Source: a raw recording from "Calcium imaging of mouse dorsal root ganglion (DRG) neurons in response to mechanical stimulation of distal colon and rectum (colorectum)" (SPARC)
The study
The authors remove mouse colorectum, spinal nerves and attached T12 to S1 DRGs, keep them in warm Krebs solution, and image sensory neurons while the colorectum is distended, sheared by fluid flow or exposed to chemicals. The aim is to characterise the chemosensitivity of colorectal afferents and where they lie in the ganglia.

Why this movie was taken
It is one of many recordings, not chosen for its content, and may be uneventful. It shows an L6 DRG of a female mouse, 16 weeks, zymosan group. The file name gives the stimulus as mucosal shear; onset times are not recorded. "Lyr2" is not explained. VGLUT2 neurons express GCaMP6f (brighter when calcium rises); only a small share serve the colon. Top: widefield fluorescence, reduced in size. Bottom: the same field, aligned, showing local rise over baseline relative to surroundings (black none, white 7%), lightly smoothed in space and time. It hides field-wide changes; movement, focus shifts or debris can light it up, and rings or crescents are probably dust. 175 of 2100 frames kept (1 in 12), about 0.2 s apart over about 35 s, timed from this mouse's other recordings; brief events can be missed. Scale unknown.

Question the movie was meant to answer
Do any neurons in this ganglion change calcium during the recording with colorectal mucosal shear, and if so which, when and for how long?

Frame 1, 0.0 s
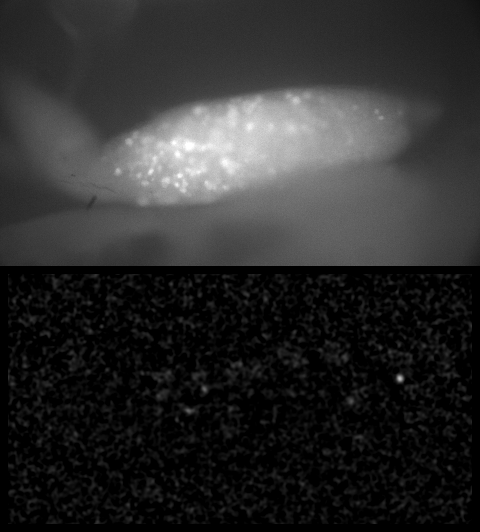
This L6 ganglion houses the cell bodies of sensory neurons. Each normally sends one axon branch to the periphery, for a few of them the colorectum, and another toward the spinal cord. Shear along the mucosa should open mechanically gated channels in colonic endings or act through epithelial signals. Spikes then travel up the nerve, and if they invade the soma, voltage-gated calcium channels open and GCaMP6f brightens. Zymosan is commonly used to inflame the colon and sensitize such afferents, though one recording cannot show that effect.

At this moment most VGLUT2 neurons appear to be at rest. Many somata are bright, packed densely at one end of the ganglion beside the thick nerve trunk and sparser elsewhere, but steady brightness reflects indicator level, resting calcium and depth as much as activity. The exception is one small soma near the opposite, tapered end, which already stands clearly above its own baseline while its bright neighbours do not. Its compact, cell-sized signal suggests raised calcium, either from ongoing firing or the tail of an earlier transient. A few mid-ganglion spots are much weaker and uncertain. With shear onset unknown, this early signal could be spontaneous or evoked.

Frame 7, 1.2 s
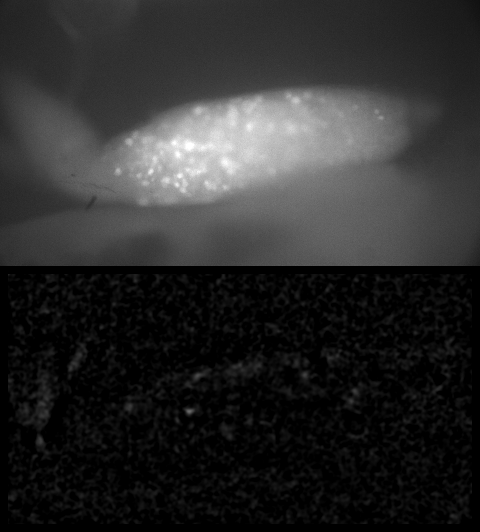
The small soma at the tapered end is clearing its calcium: its GCaMP6f signal falls steadily from the first frame, is faint by about 0.6 s and lost in the noise by about 1.0 s, and its spot in the ganglion itself dims too. That favours the earlier "tail of a transient" reading over sustained firing. A decay this quick suggests one or a few spikes before recording began, with membrane pumps, the ER and mitochondria then probably removing the calcium. Its onset was missed, so shear cannot be credited.

No other neuron convincingly fires. A soma lying deeper into the same end becomes faintly raised from about 0.4 s, too weak yet to call. A weak mid-ganglion spot fades over the same second, while another persists as a wedge on the edge of one of the brightest somata, as a slight shift of that cell would produce. By 1.2 s a faint, broad signal follows the nerve trunk and the ganglion's upper margin. Tissue movement or a focus change, perhaps transmitted from the flow, explains this better than many axons firing together.

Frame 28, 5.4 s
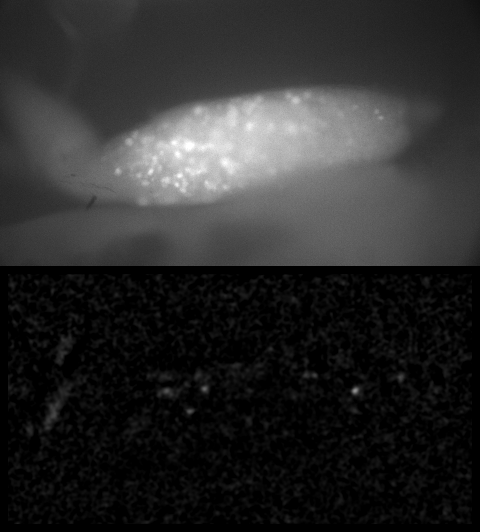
A second neuron at the tapered end, lying deeper than the one that cleared, is now probably firing. Faintly raised since the first second, its GCaMP6f signal strengthens by 2.6 s and climbs slowly through 5.4 s, while the trunk signal beside the ganglion comes and goes. Calcium that builds for this long, when the first cell cleared within about a second, suggests repeated spikes topping up entry faster than pumps remove it, although a slow drift cannot be excluded for so small a rise. The first cell shows only a small, brief rise at 3.4 to 3.8 s and starts to brighten again from 5.2 s.

A weaker candidate lies mid-ganglion, just above the brightest somata. It is the spot that faded in the first second; it returns between 3.4 and 4.0 s and persists, so a modest response is plausible. A faint spot near the dense cluster is evident only at 5.4 s and needs confirmation.

The trunk signal vanishes, returns and changes shape, strengthening the case for movement. The wedge on the bright soma remains likely displacement. So far the whole field has hardly shifted, so this scattered activity probably precedes any strong mechanical stimulus.

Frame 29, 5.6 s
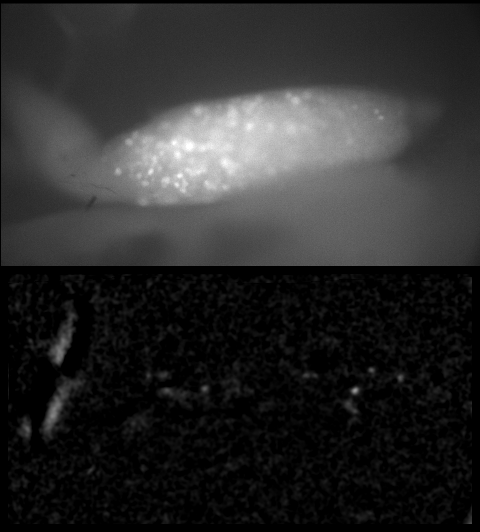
The preparation shifts during this interval, so movement, not a new wave of firing, explains most of the change. The registered field jumps, exposing blank margins. At the same moment the nerve trunk signal strengthens into long bands beside dark troughs, the pattern of a displaced tissue edge; axons firing together would not be expected to darken their neighbours. The wedge on the bright soma disappears with the same shift, supporting the earlier displacement reading. In this ganglion's distension recordings the field shifts the same way at each of four steps, so the pull on the tissue probably marks the onset of colorectal flow here too, though no record confirms it.

The deeper neuron at the tapered end keeps its compact GCaMP6f signal at nearly the same strength, so its calcium probably remains raised by continuing spikes or slow clearance. The mid-ganglion candidate also holds its position but is slightly weaker. The tapered-tip spot, the same soma that was raised at the start, strengthens a little, whereas the spot near the dense cluster smears out and loses support. A small new spot near the tapered end and a streak below the active neuron coincide with the shift, so neither yet counts as firing.

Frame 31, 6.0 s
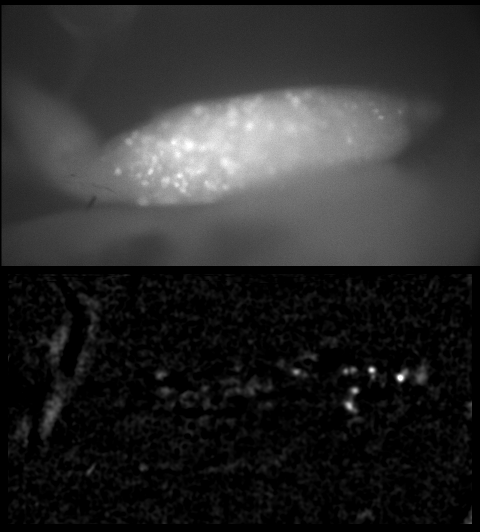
A group of small neurons at the tapered end brightens almost together, most likely because colorectal afferents start firing as the tissue is pulled, though the moving ganglion may also bring some into focus. The tapered-tip soma and the small one that appeared with the shift strengthen at 5.8 s and again by 6.0 s, and the tip cell now shows in the ganglion itself. The streak below the active neuron resolves into a visible soma, so it is more than a smear. A fainter pair and a spot along the upper margin join.

Two bright neighbours among these cells barely change, which favours calcium entry. So do this ganglion's other recordings: the tip and row somata rise together as the field shifts in its other shear trial, and in a distension trial they rise at the first, small shift while the row cell is nearly silent at the largest one, so their signals do not scale with displacement. Against it, the field is still shifting, the trunk bands rearrange, a diffuse glow appears at the tip, and a ring forms around a soma in the dense cluster, as defocus would produce. Signals that outlast the movement and then decay cell by cell would support firing. The original active neuron stays raised, while the mid-ganglion candidate weakens further.

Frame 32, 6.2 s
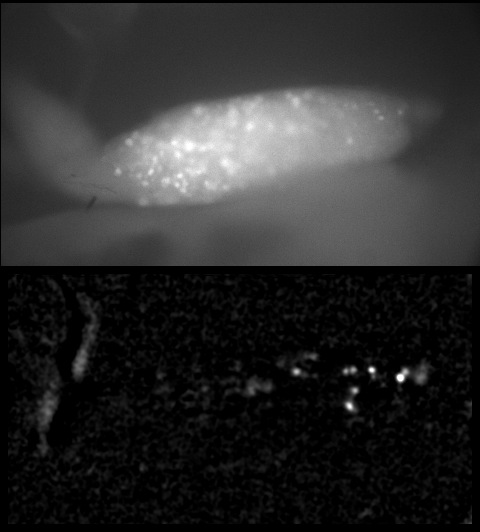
The small neurons at the tapered end load still more calcium while the movement-related pattern elsewhere changes, which modestly favours firing over displacement. The soma beside the active neuron, the row cell, the paired somata and the tip cell's touching neighbour all strengthen in place from 6.0 to 6.2 s, the tip cell gains further in the ganglion itself, and only the original active neuron holds level. Meanwhile the ring and spots in the dense cluster mostly fade, and the trunk bands slide into a new arrangement, showing that this tissue is still moving. Continuing spikes, each adding calcium before the last has cleared, would produce such a climb.

A lasting tilt or focus change at this end could contribute, and the diffuse glow beyond the tip cell persists with them, so the test is still whether the cells decay separately. The upper-margin spot now sits beside an arc around a bright soma, and a broad patch strengthens next to another bright mid-ganglion cell. Both look more like displacement than firing.

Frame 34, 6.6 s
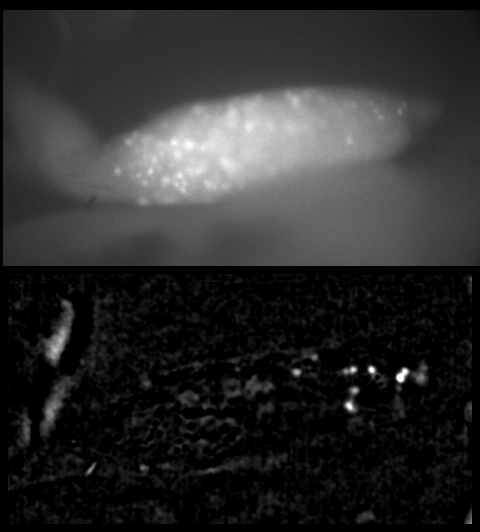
The ganglion is moving again, mostly out of focus at its dense end, while the small neurons at the tapered end keep or increase their raised calcium. In the dense cluster the somata soften and turn into dark holes with faint rims by 6.6 s, just as fine fibres on the nearby trunk blur away. Cell bodies losing sharpness explain this better than many neurons falling silent together. The lines along both ganglion margins and the shifted trunk bands fit the same displacement.

At the tapered end, the active neuron and the cell beside it barely change. The tip cell's neighbour strengthens and now shows as a distinct small soma, and one of the paired somata brightens while the other does not, so these two may be firing further or coming into focus. Two bright somata nearby do not brighten; they lose contrast and gain small dark rims, so focus is getting worse, not better, for cells here too. That favours calcium entry, though depths may differ. No cell has yet decayed separately.

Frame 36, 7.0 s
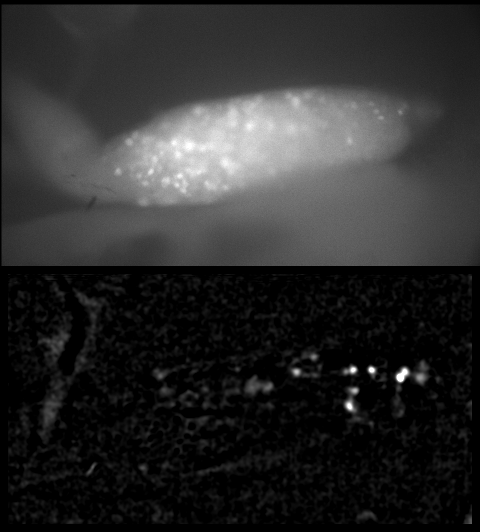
The tissue is settling back while the small neurons at the tapered end stay raised, which strengthens the case that they hold extra calcium. Between 6.8 and 7.0 s the bands beside the nerve trunk fade sharply. Fine fibres on the trunk and somata in the dense cluster regain their edges, and the cluster's dark holes become shallower. That quick, joint recovery confirms the earlier dimming there was defocus, not neurons falling silent.

Through the same reversal, the active neuron, the cell beside it, the paired somata and the tip pair keep nearly the same GCaMP6f signal. They have now held for about a second, longer than the first cell's whole visible decay, so repeated spiking is probably topping up calcium. A lasting tilt at this end is still possible, since the trunk has not fully returned and the glow beyond the tip persists. The upper-margin spot and mid-ganglion patch also remain, but with faint arcs nearby they stay uncertain.

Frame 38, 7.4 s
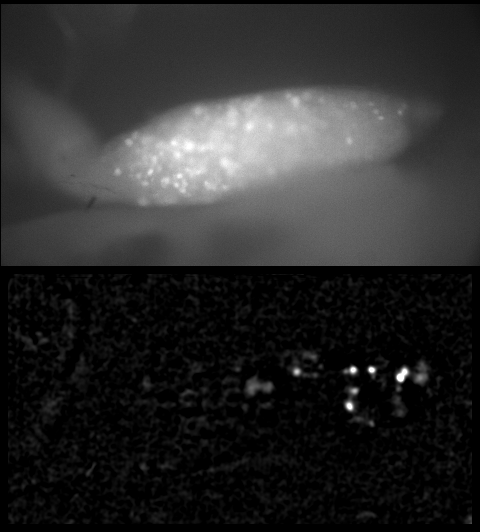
The small neurons at the tapered end keep their calcium raised after most of the movement elsewhere has ended, passing the first half of the earlier test. By 7.4 s the bands beside the nerve trunk, the line along the lower margin and the rings in the dense cluster have faded almost into the noise. The active neuron, the paired somata and the tip pair hold nearly the same GCaMP6f signal, so they are not simply following the displacement seen at the trunk. Ongoing spikes or slow calcium clearance could sustain them.

The second half, separate decay, is still missing. The glow beyond the tip also persists, and because it is not cell-shaped, this end may have settled at a slightly different tilt. The upper-margin spot stays compact while its neighbouring arc weakens, making it a somewhat better candidate. The broad mid-ganglion patch also outlasts the movement, but could be out-of-focus cells or a lasting shift.

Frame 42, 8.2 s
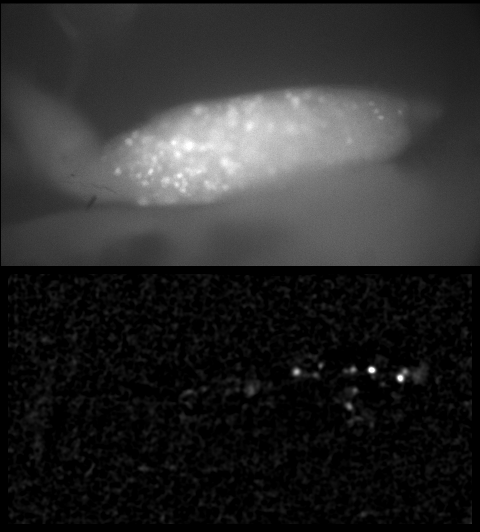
The small neurons at the tapered end are now parting ways: some clear their calcium while others keep it raised, the separate decay the earlier test was waiting for. From about 7.6 s, GCaMP6f falls steadily in the two somata lying deeper into this end and in the left-hand cell of the upper row. The lowest of these and the upper-row cell also dim in the ganglion itself. Meanwhile, the next cell along the row stays just as bright there, at about 13% above its surroundings. Both members of the tip pair lose signal in the ganglion, the neighbour by more than half and the tip cell by about a third, though the tip cell is still too bright for the display to show it.

Firing has therefore probably stopped or slowed in the fading cells, leaving pumps and stores to clear calcium, while the row cell still spikes and the tip cell probably fires less than at first, as an adapting afferent would. The field stays slightly displaced as they separate, which a shared tilt would hardly allow. Refocusing may still add to the fall, since the broad mid-ganglion patch fades too, weakening it as a response. The upper-margin soma holds as its arc fades, making it a better candidate.

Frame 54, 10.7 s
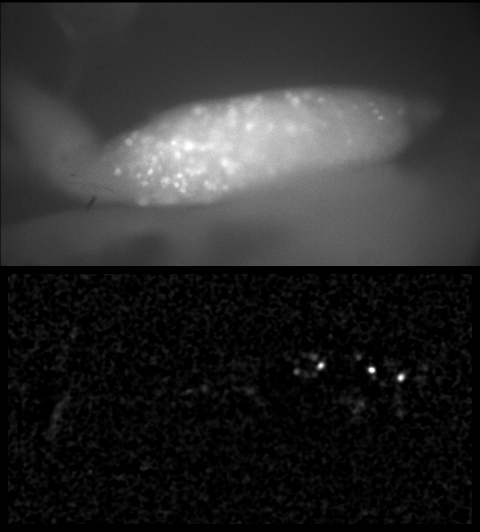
Two small neurons at the tapered end keep their calcium raised while their companions finish clearing theirs, so the group has sorted into brief and sustained responders. The deeper somata lose their cell-sized GCaMP6f signal by about 9.1 s, leaving a diffuse patch, and the left-hand row cell is nearly at baseline by 9.5 s. The next row cell and one tip-pair member persist, now raised for about five seconds, probably by repeated spiking. In the ganglion itself both have slipped, the row cell by roughly a quarter and the tip cell to less than half its peak rise, so firing has probably slowed since onset. The tip cell's neighbour is back at its resting level there. The glow beyond the tip disappears by 9.1 s without taking the two along, which weakens lasting tilt as their explanation.

Another small neuron near the upper margin, faint at 7.8 s, brightens steeply from 8.2 s and is still climbing slowly at 10.7 s, also becoming clearer in the ganglion itself. Slow recruitment or late summation of spikes is plausible, and the field is not shifting enough to explain it. Weak spots partly encircle its bright neighbour, and displacement may contribute to those. The earlier upper-margin candidate fades into that broken ring and now looks less convincing. A faint trunk band at 10.7 s shows movement has not ended.

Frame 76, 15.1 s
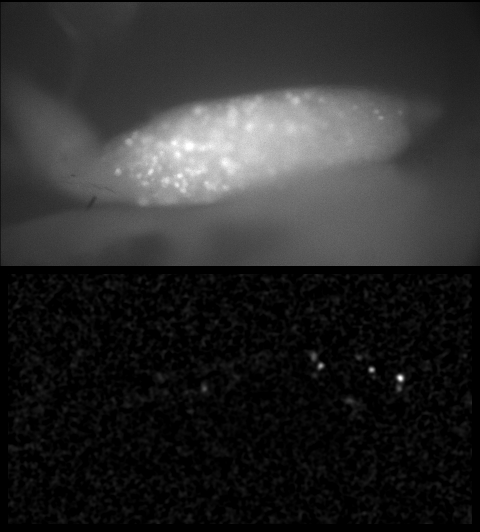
The small neuron at the tip clears most of its calcium and then fires again, showing that its activity comes in bouts. Its GCaMP6f signal falls to about a quarter by 11.5 s, climbs in the same soma by 12.1 s, is strong by 12.9 s and stays up through 15.1 s. Because it can empty in under 0.8 s, its earlier long elevation was probably held up by repeated spikes, and slow clearance now looks unlikely. Other responders do not vanish with it, and its signal stays high while the trunk band comes and goes, so movement is a poor explanation.

The row neuron runs down unevenly: it steps down by 12.1 s, holds, sags to about 14.4 s and then partly recovers by 14.9 to 15.1 s, so it too seems to pause and resume rather than simply clear. The upper-margin neuron drops partly and then levels off as the broken ring fades. A deeper spot brightens at 11.5 to 12.1 s and disperses, too diffuse to call firing. Such cell-by-cell timing fits irregular firing in individual afferents adapting to a sustained stimulus.

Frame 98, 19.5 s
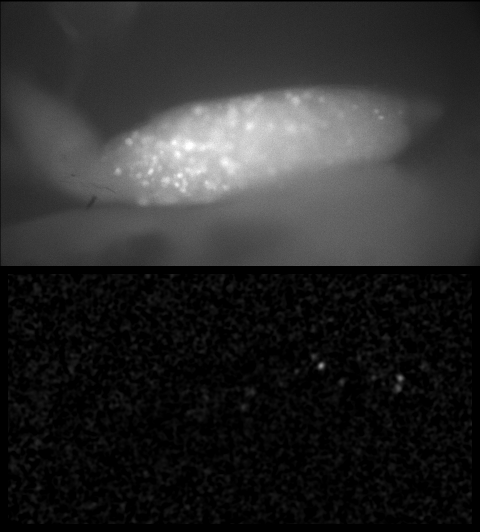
The tip neuron ends its second bout and then probably begins a weaker one. Its GCaMP6f signal drops sharply by 15.9 s, is lost in the noise by about 17.3 s, and partly returns in two small rises, at 18.5 and 19.5 s, though its soma stays dimmer in the ganglion than at 15.1 s. This fall is slower than its earlier clearance, so spikes probably tapered off. A separate faint spot just deeper than it, not its earlier touching partner, stays weakly raised throughout, which argues against focus alone causing the dip. The return is small, however, and faint trunk bands show slight movement.

The row neuron stays raised to about 16.3 s, drops by 17.1 s, fires a brief extra bout at 17.5 to 17.9 s and then nears noise by 18.7 s. The upper-margin neuron holds nearly steady while the spot beside it brightens, peaks at about 16 to 18 s and fades; that spot lies on a soma that responds strongly in this ganglion's other recordings, so it is probably a weak responder. Firing has dwindled to a few cells. The ganglion is still held slightly displaced, so adaptation seems likelier than the end of shear.

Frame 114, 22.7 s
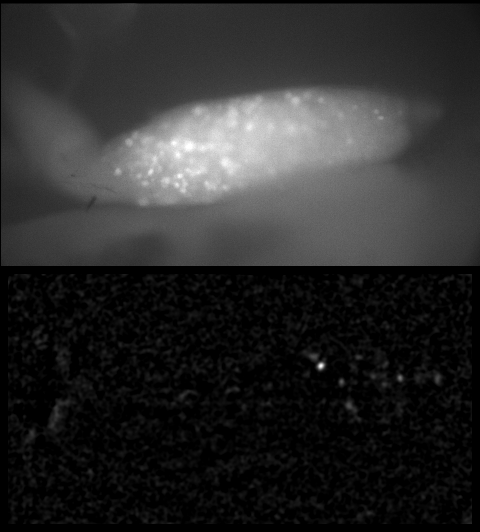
The upper-margin neuron and the tip neuron both load more calcium, so the afferent response picks up again. The upper-margin soma's GCaMP6f signal climbs from about 20.5 s, is strong by 21.7 s and stays high through 22.7 s, probably because it is spiking faster. The tip neuron dips at 19.9 s, recovers to a sharp peak at 21.7 s and falls steeply by 22.1 s, a short third bout, while the faint spot deeper than it fades. Both rises begin while faint trunk bands are present but peak once these are gone, and the two cells then diverge, so firing explains them better than movement.

The row neuron returns briefly at 19.9 to 20.9 s, in its old place beside a bright soma; this coincides with the trunk bands, so displacement may contribute. A small soma just deeper than the upper-margin neuron also appears at about 19.3 to 20.3 s, sags, and climbs again by 22.7 s, a possible slow response. A soma lying deeper into this end, one of the early brief responders, brightens weakly from 21.1 s. Arcs in the dense cluster and a spot beyond the tip suggest residual movement. The bouts fall while the ganglion is still displaced, as expected if shear continues.

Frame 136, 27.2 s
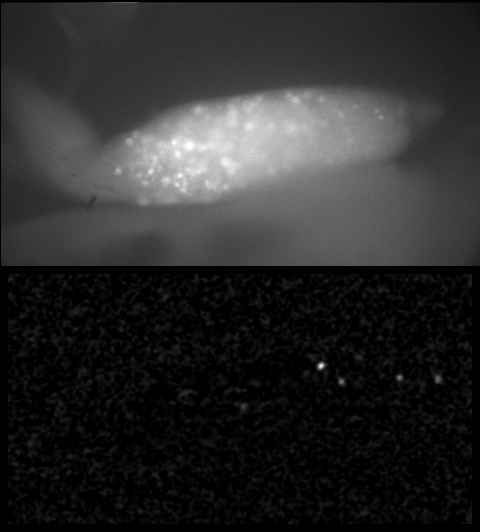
The upper-margin neuron stays loaded with calcium throughout, its GCaMP6f signal strong in every frame while the trunk bands come and go. Having held since about 21.7 s, it is probably still spiking repeatedly. The small soma just deeper than it keeps climbing, clearer by 23.5 s and sustained to 27.2 s whether or not the tissue shifts, so a modest response is plausible, though so slow a rise could also be drift.

The tip neuron flickers. Its signal nearly vanishes at 23.5, 24.9 and 26.6 s and returns at about 24.2, 25.6 and again from 27.2 s. The strongest return, at 25.6 s, comes without a trunk band, so movement does not explain them all; brief bouts of one or a few spikes fit better. In comparable colorectal preparations single spikes give separate GCaMP6f transients up to about 4 Hz [PMC6513768], and cells elsewhere in the ganglion do not flicker with it.

The soma lying deeper into this end flickers out by 25.7 s. The spot beyond the tip persists and becomes more compact, so a response is possible, though it could be a shifted tissue edge. A weak mid-ganglion spot also persists. Activity remains confined to scattered cells.

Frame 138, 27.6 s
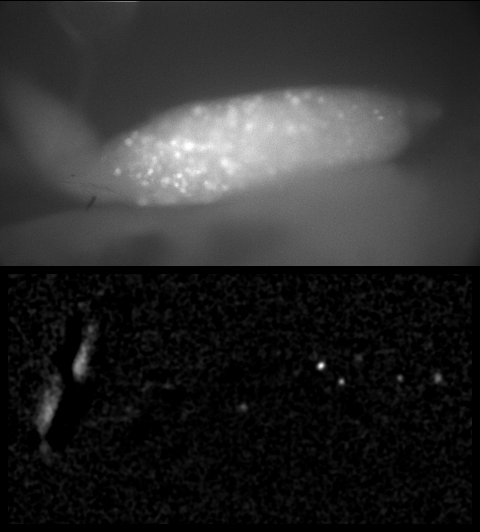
The nerve trunk is being displaced again, while the responding neurons hold most of their calcium. Bands flanked by dark troughs appear along the trunk at 27.4 s and strengthen by 27.6 s as the field starts to slip back toward its original position. Mass axonal firing would not produce those troughs, so tissue movement remains the better explanation, and a return of this kind could be the pull of the flow being released.

The upper-margin neuron keeps its strong GCaMP6f signal, and the small soma just deeper than it stays raised, perhaps slightly brighter. Both were already raised before this shift, so it did not create their signals; continued spiking probably sustains the stronger one. The tip neuron weakens somewhat by 27.6 s, but this small drop during movement cannot yet be read as calcium clearance. The weak mid-ganglion spot and the one beyond the tip persist. The latter lies on the narrow tissue projection there, so a tissue edge is still possible. No new neuron is convincingly recruited.

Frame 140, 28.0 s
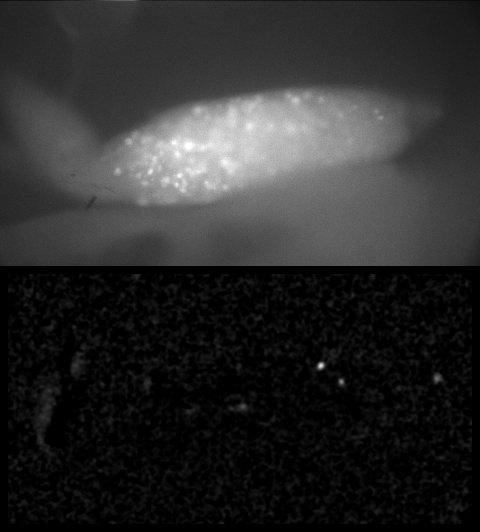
The tip neuron is probably clearing its calcium as the ganglion settles back into its starting position, while the upper-margin neuron remains loaded. The displaced margins seen since 5.6 s are gone by 27.8 s, much as they go after about 22 s of displacement in this ganglion's other shear recording, so flow has probably just stopped, although no stimulus record confirms it. The tip cell's GCaMP6f signal is faint by 27.8 s, when the nerve trunk bands are still strong, and is lost in the noise by 28.0 s, when those bands fade. Its speed matches this cell's previous quick clearance. Displacement alone did not keep it bright, since it had emptied several times while the tissue was still shifted, so a halt in firing fits best; a small focus change could still contribute.

The upper-margin neuron stays strong throughout, and the small soma just deeper than it remains clearly raised. Residual spiking or slower clearance could sustain the stronger cell. The spot beyond the tip also persists, but its place on the tissue projection leaves its identity open. The mid-ganglion spot stretches sideways as the tissue settles, weakening it as a responding cell. No new neuron convincingly joins.

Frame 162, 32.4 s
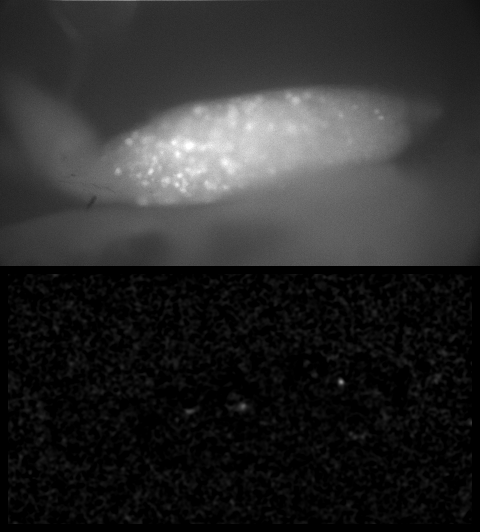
The upper-margin neuron finally clears its calcium, while the small soma just deeper than it becomes the main raised cell. The first cell's GCaMP6f signal, strong at 28.0 s, is faint by 28.8 s and lost by about 29.4 s, and its soma also dims in the ganglion. After about twenty seconds of elevation, so quick a fall suggests that repeated spikes had held calcium up and then stopped. It follows the tissue's return to its starting position within a second or so, and the tip neuron stays quiet, so the end of shear probably silenced both.

The neighbour strengthens by 28.8 to 29.4 s and stays raised to 32.4 s, a little lower near the end. Its extra gain came just after the tissue settled, and in this ganglion's other recordings the same spot loses contrast when the field is displaced and recovers afterwards, so part of this rise is probably optical. The upper-margin cell's opposite change still argues against focus for its own fall.

The spot beyond the tip fades by 30.2 s as the trunk bands subside, so it was probably a shifted tissue edge. The mid-ganglion spot persists weakly, and the arc beneath a bright dense-cluster soma is likely displacement.

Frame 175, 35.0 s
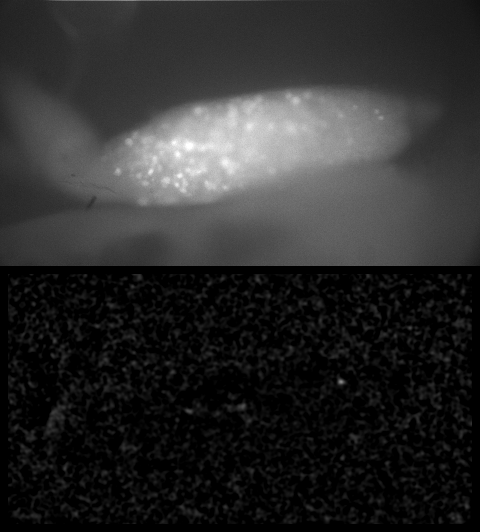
The small soma just deeper than the upper-margin neuron is now the only cell still holding a raised signal. Its GCaMP6f signal stays compact and nearly level from 32.4 to 35.0 s, while the trunk band appears at 32.8 to 33.2 s, vanishes and returns faintly at 35.0 s. It has been raised for about fifteen seconds and has outlasted the probable end of shear by seven, which fits slow, continuing firing less well than slow clearance or a small lasting shift; without a decay before the recording ends, none can be excluded. The upper-margin and tip neurons stay quiet.

The mid-ganglion spot stretches sideways and persists alongside the arc under the bright dense-cluster soma, so both probably reflect lasting displacement.

Overall, a few small neurons toward the tapered end changed calcium, some for about two or three seconds and others in bouts or for many seconds, almost entirely while the ganglion was displaced between about 5.6 and 27.8 s. Several of the same somata respond again in this ganglion's other shear and distension recordings, so they are very probably colorectal afferents driven by the stimulus. The missing stimulus record and the early activity before 5.4 s keep that short of proof.

